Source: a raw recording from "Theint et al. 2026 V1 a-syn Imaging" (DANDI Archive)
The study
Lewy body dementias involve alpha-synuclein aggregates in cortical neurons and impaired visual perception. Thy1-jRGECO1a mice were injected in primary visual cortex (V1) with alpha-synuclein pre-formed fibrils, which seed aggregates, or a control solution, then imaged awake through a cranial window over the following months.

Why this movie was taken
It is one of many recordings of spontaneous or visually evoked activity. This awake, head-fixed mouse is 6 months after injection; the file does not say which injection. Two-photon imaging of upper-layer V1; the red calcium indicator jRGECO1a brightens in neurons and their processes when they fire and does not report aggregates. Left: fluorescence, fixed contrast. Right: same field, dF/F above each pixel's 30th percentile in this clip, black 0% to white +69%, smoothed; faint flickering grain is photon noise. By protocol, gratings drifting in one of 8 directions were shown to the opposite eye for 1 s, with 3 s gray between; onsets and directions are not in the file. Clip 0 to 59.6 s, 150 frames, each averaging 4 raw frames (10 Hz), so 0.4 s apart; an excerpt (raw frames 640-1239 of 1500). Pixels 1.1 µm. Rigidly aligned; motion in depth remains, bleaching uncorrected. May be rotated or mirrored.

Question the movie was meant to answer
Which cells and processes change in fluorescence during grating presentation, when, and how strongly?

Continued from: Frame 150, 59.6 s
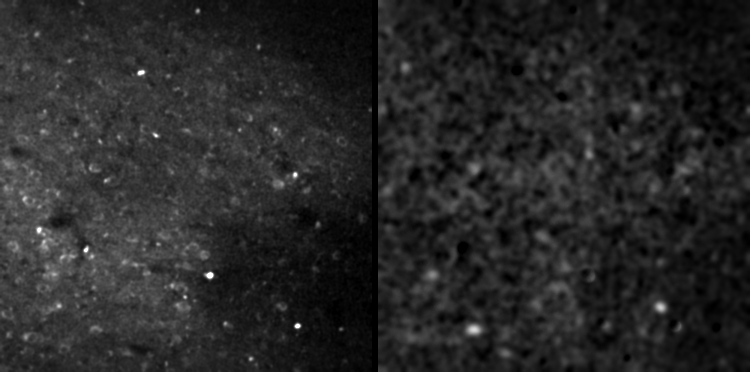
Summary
Pyramidal neurons take up calcium when they spike, and jRGECO1a brightens with it. The neuropil, which pools many dendrites and axons, reports shared activity. Over this minute the network alternated between near-silence and broad neuropil rises, with a small, changing set of neurons bursting each time. The alternation kept a 4.0 s period to the end. Peaks came at 3.6, 7.6, 10.8, 15.6, 19.6, 23.6, 27.6, 31.6, 39.6, 44.0, 47.6, 51.2, 55.6 and 59.6 s, and lows about 1.6 s later, deepest at 12.8, 24.8, 29.2-29.6, 33.2, 49.2 and 53.2 s. Around 35.6 s the rise came early (34.4-34.8 s), and the lows near 40.8 and 44.8 s were shallow. Rises between peaks, such as 38.0 and 41.6 s, did not follow the rhythm and were probably spontaneous. Individual somata exceeded +69%, then usually faded within 0.4-1.6 s. Because the sensor halves in under 0.2 s in these mice (PMC6181368), slow fades probably mean continued spiking. Most rises and lows occurred with the plane in focus and the steady bright bodies unchanged; the exception is 44.0-44.4 s, when a depth shift exaggerated the burst. The network's average activity showed no lasting change. Visual drive, arousal and local recurrent input probably combine here.

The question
Partly. The movie shows which neurons and processes change, when, and roughly how strongly. Sparse somata reach or exceed +69% (0.0, 4.0-4.4, 13.6, 16.0, 38.0, 43.6-44.0 s). Neuropil rises are weaker and widespread: whole-field fluorescence peaks typically about 10% above its median (5-27%) and falls up to 18% below it. Streaks beside some somata may be dendrites (11.2, 44.0 s). Position in the 4 s cycle explains about half of the variation in whole-field signal. Two recordings of this mouse without gratings, and one of another mouse, show no such rhythm. Of two other mice shown gratings, one has it, at nearly the same time counted from the start of its recording, and one does not. Shared activity here is therefore very probably locked to the gratings. If each block is 3 s gray then 1 s grating from the recording's start, the response builds during the grating and is followed by a dip below baseline. Movement or arousal evoked by each grating could still contribute. Grating directions, and hence direction preference, cannot be read, nor can any effect of fibrils, because the injection is unknown.

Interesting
1. One upper-left neuron fires late in seven of the cycles (4.0, 16.0, 20.0, 36.0, 40.0, 48.0, 52.0 s), each time just as the shared activity collapses, and at no other phase. It may respond to grating offset, or slowly, to certain directions. I am confident of the locking, unsure of the cause. Stimulus logs, with gratings of different durations, would separate offset from slow responses.

2. A centre neuron and a lower-left neuron are active in the same rises at 0.0, 11.6-12.0, 31.6-32.4 and 43.6-44.0 s. They may share a preferred direction. Confidence is moderate, because each also fires weakly or strongly without the other (23.6 and 41.2 s) and the last event includes a depth shift. Sorting trials by direction would test this.

3. Several compact bodies stay bright with little dF/F throughout, and their unsaturated edges do not follow the shared signal. They may be jRGECO1a stored in lysosomes, known in these mice (PMC6181368), or lipofuscin or unhealthy cells. I am confident they are steady, but not of their identity. Emission spectra and matched histology for lysosomes, lipofuscin, cell death and phosphorylated alpha-synuclein would separate these.

